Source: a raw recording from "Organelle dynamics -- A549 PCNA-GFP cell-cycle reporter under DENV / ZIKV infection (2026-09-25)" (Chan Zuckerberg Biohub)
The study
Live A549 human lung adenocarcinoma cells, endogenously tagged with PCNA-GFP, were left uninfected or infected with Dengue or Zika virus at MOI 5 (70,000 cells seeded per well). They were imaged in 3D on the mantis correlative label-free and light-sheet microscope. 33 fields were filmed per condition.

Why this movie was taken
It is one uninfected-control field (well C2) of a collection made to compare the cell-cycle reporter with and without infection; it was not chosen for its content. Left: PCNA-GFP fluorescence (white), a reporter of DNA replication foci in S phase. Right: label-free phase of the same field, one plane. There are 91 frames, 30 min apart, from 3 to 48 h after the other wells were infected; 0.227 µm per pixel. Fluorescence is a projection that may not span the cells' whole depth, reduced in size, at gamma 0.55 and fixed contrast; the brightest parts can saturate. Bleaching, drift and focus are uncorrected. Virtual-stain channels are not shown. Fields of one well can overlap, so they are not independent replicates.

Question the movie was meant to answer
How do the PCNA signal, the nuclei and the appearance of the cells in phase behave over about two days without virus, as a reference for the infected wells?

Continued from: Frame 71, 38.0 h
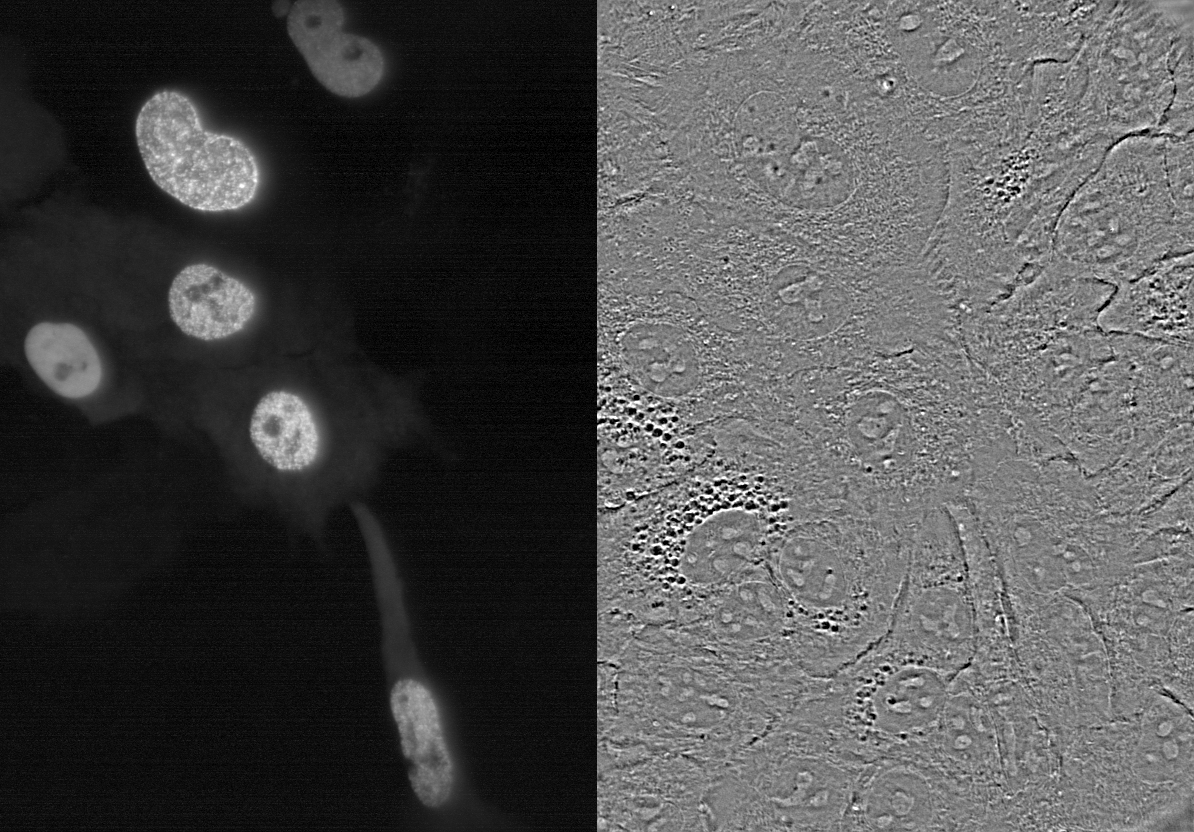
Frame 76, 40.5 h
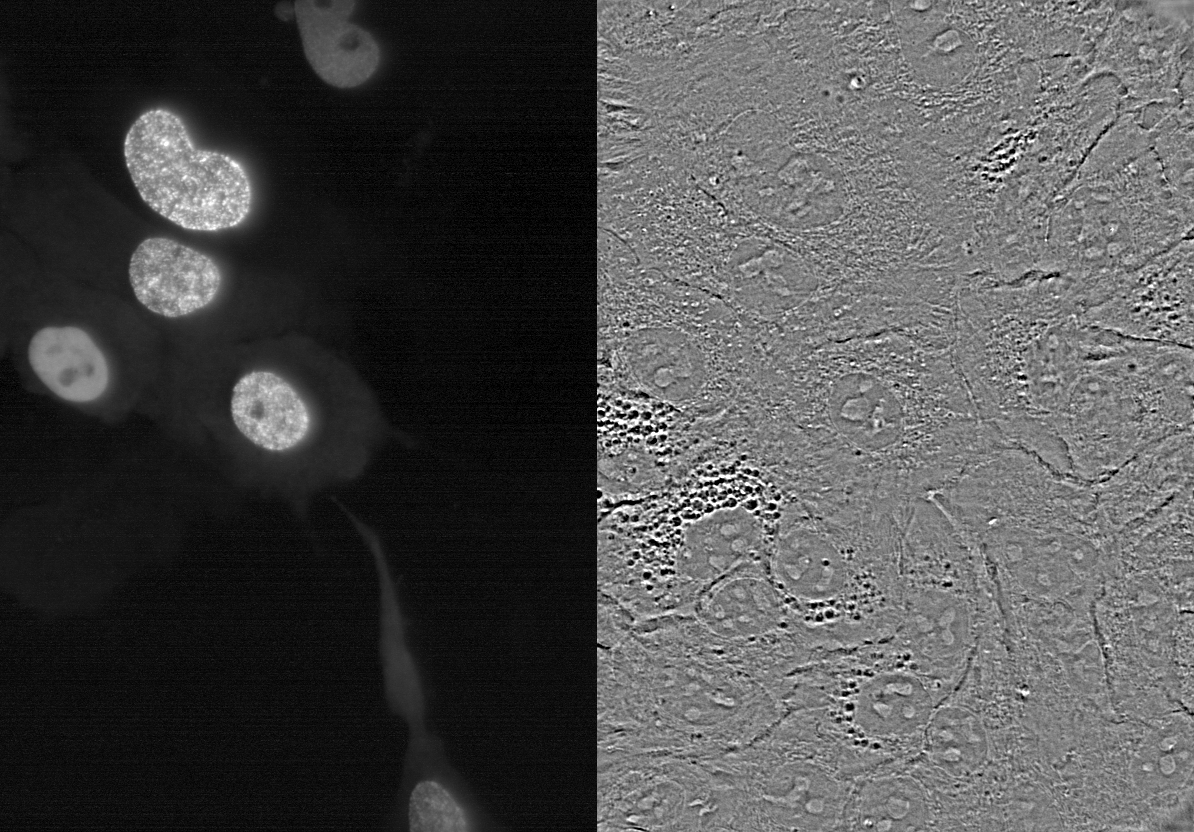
The upper-middle central daughter moves from early toward mid S phase. From 38 to 39.5 h, PCNA fills its formerly dark nucleolar areas, and by 40.5 h its foci are patchier, while phase still shows nucleoli. Replication is therefore probably reaching perinucleolar chromatin, about 6 h after entry and roughly at its parents' pace. The lower-middle daughter, which entered about 2 h later, starts the same change: one dark area fades, but the main one persists.

The left daughter stays smooth, with dark nucleoli, after about 14.5 h in G1. A prolonged G1 or a pause looks increasingly likely, though neither proves withdrawal from the cycle.

The bean-shaped multipolar nucleus keeps its PCNA rim and many separate foci, so it is still replicating 14 h after entry, supporting a slow S phase. The bilobed nucleus remains smooth.

The elongated cell's nucleus migrates partly out of view while its rear tip hardly moves, thinning the trailing process to a thread. Slow release of rear adhesions probably causes this stretching.

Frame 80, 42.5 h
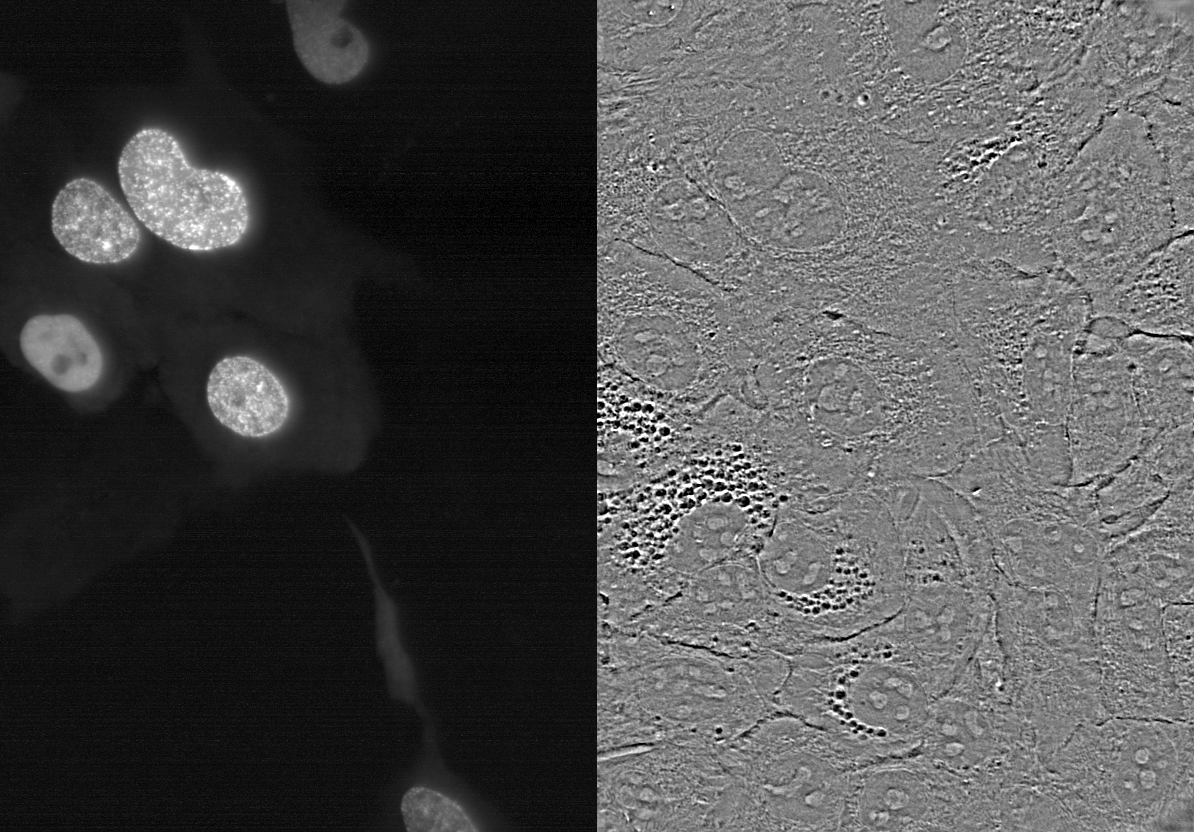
Two central daughters advance through mid S phase at roughly their parents' pace. The upper-middle nucleus, about 8 h after entry, gains a beaded PCNA rim by 42 h and patchier, brighter interior foci, as peripheral heterochromatin probably begins replicating. It also slides about one nuclear diameter around the bean-shaped nucleus without interrupting S phase. In the lower-middle nucleus, about 6 h in, PCNA largely fills the remaining dark area while phase still shows nucleoli, repeating the probable move to perinucleolar chromatin.

The bean-shaped multipolar nucleus shows more discrete foci over a smoother background, with bright patches at its rim. It is probably nearing late S after 16 h, strengthening the case for slow replication.

The left daughter stays smooth after about 16.5 h in G1, still unable to distinguish a long G1 from arrest.

The elongated cell's rear tip holds until 41.5 h, then pulls back by 42 h. Its trailing adhesions have probably begun to release, as the earlier stretching suggested.

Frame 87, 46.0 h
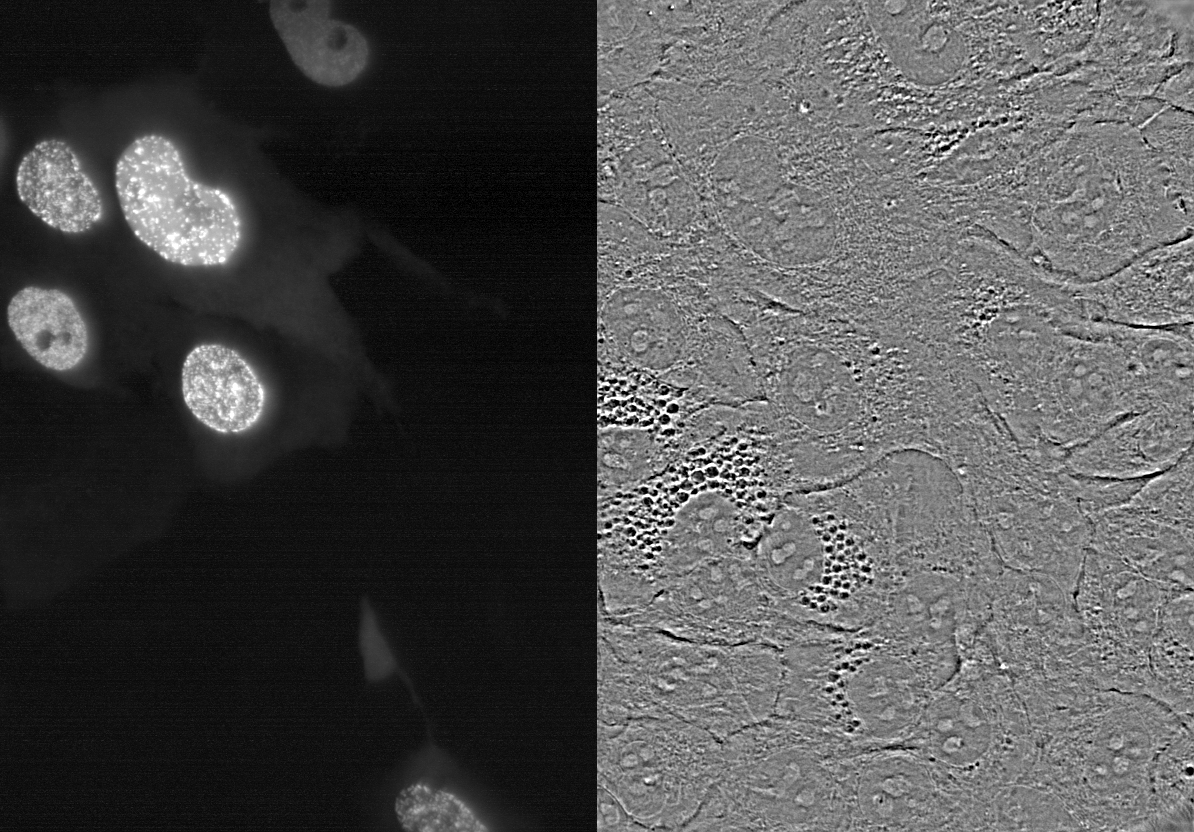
The left central daughter finally enters S phase, so its smooth PCNA reflected a long G1, not permanent arrest. It is smooth at 42.5 h and packed with coarse foci around dark nucleoli by 43 h; these become finer by 45–46 h, repeating its relatives' early-S pattern. Its G1 lasted roughly 17 h, more than twice that of the first entrants and about 6.5 h longer than its own sister's, so even sisters can differ widely in when they commit to S phase.

The bean-shaped multipolar nucleus reaches late S about 19 h after entry: fewer, larger, brighter foci stand out from a smoother background, with an especially bright rim patch near its indentation, probably a late-replicating heterochromatin block. Its foci have not cleared, so S phase is far longer than the central parents' 12–13 h. The upper-middle and lower-middle daughters gain more distinct interior and rim foci as they advance from mid toward late S.

The elongated cell's rear tip retracts into a blunt swelling joined to the nuclear region by a thread, supporting delayed adhesion release.

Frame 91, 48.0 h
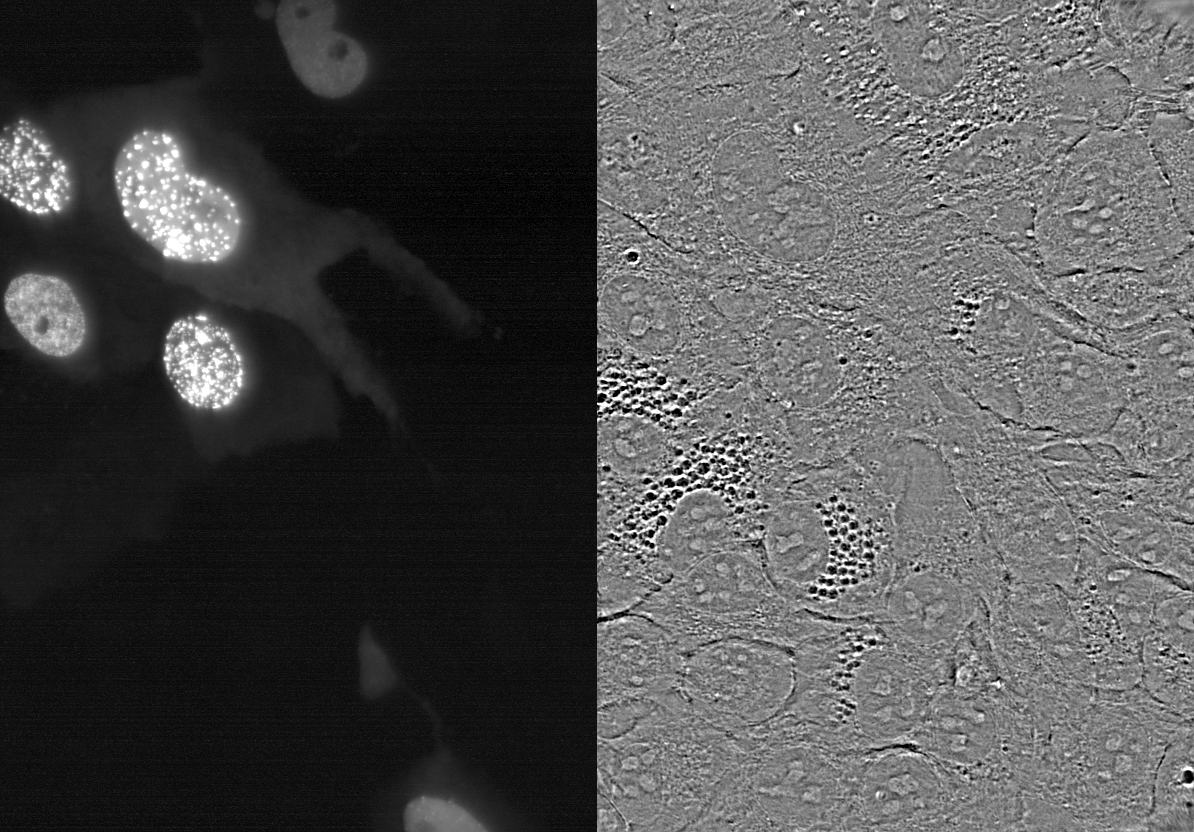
The elongated daughter finishes DNA replication and enters G2. In the visible part of its nucleus, PCNA foci become fewer and larger through 47.5 h and are gone by 48 h, leaving brighter, smooth nucleoplasm, as expected if clamps unload and refill the free pool. Its S phase lasted about 14 h, slightly longer than its parents'.

The upper-middle and lower-middle daughters move into late S, their crowded fine foci resolving into larger, brighter ones, probably clustered heterochromatin replication sites. The left daughter keeps an early-S pattern, with one small dark nucleolar area fading.

The bean-shaped multipolar nucleus still has discrete late-S foci over a high diffuse background after more than 21 h, so its replication remains incomplete when filming ends. The bilobed nucleus stays smooth.

At the right edge, a PCNA-poor cell rounds at 46.5 h, forms two round bodies at 47 h and flattens by 47.5 h. Division therefore probably continues even in this crowded uninfected layer.

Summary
PCNA is the sliding clamp that holds DNA polymerases on the template. It is smooth in G1 and G2 nuclei, gathers into foci when loaded during S phase, and spreads through the cell at mitosis. The two central cells stayed smooth until about 10 h and entered S by 11 h. Their foci went from fine to rim-associated to few and large, then cleared by 23.5–24 h. They divided at 26 and 27 h. Their four daughters entered S at about 34, 34.5, 36.5 and 43 h; one finished by 48 h. The large top cell left S by 17 h, entered mitosis by 19 h and split abnormally at 20.5–21.5 h into three cells, one binucleate and one with a probable micronucleus (22 h). All four main nuclei began replicating by 27 h, but later progress diverged. Meanwhile PCNA-poor neighbours rounded, divided and respread repeatedly, and cells closed much of the bare substrate into a crowded layer.

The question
Partly. As a description of uninfected cycling, the answer is clear for a few cells. PCNA alternates between smooth (3 h, daughters at 28 h), early-S foci (11, 34–36.5 h), larger late-S foci (22, 47.5 h) and diffuse mitotic signal (19–20, 25–26.5 h). In the central cells, S lasted about 12–13 h and G2 1–2.5 h; daughter G1 lasted 7–17 h. Nuclei and nucleoli stay visible in phase except during mitosis, and cells crowd together without widespread death (22, 38, 48 h). As a population reference it is weak: labelled lineages descend from three cells, one of which divided abnormally, many neighbours show only autofluorescence-like signal with no nuclear PCNA, and no infected field is shown.

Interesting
1. Multipolar division left nuclei with different fates. The bean-shaped nucleus still had foci after 21 h, whereas the bilobed one, with a probable micronucleus since 21.5 h, lost its foci by about 34.5–36 h without showing a late-S pattern. Unequal DNA content or replication stress could explain this. The multipolar division is clear from its products, the cause is not. Label centrosomes and DNA, then stain for γH2AX, p21 and EdU.

2. One sister pair stayed together and the other did not. The right-central cell's daughters entered S half an hour apart (34 and 34.5 h); the left-central cell's daughters, born together at 26 h, entered at about 36 and 43 h, after G1 phases of about 10 and 17 h. In other cells sister G1 lengths correlate and inherited p21 can arrest one sister alone [PMC5364389], so unequal inheritance of p21 or of replication damage might be the cause. The timing is firm, but only four cells were followed; in another control field of this well, three of four related daughters stay smooth for about 20 h, so long G1 phases are not unique to this field. Test with a CDK2 sensor, p21 and 53BP1 reporters across many sister pairs.

3. Dense round droplets accumulate around several nuclei, mainly in PCNA-poor cells. One right-edge cell already holds them at 7.5–12 h; at the lower left they first ring one nucleus at about 25 h and are prominent by 38–48 h. They are probably lipid droplets, reflecting crowding or nutrient state, though vacuoles or lamellar bodies are possible; long-term A549 culture increases both lipid bodies and multilamellar bodies [PMC5085087]. Because dengue and Zika viruses exploit lipid droplets in other work [PMC7662613], this baseline matters. Test with BODIPY, LysoTracker and DGAT inhibitors at different densities.

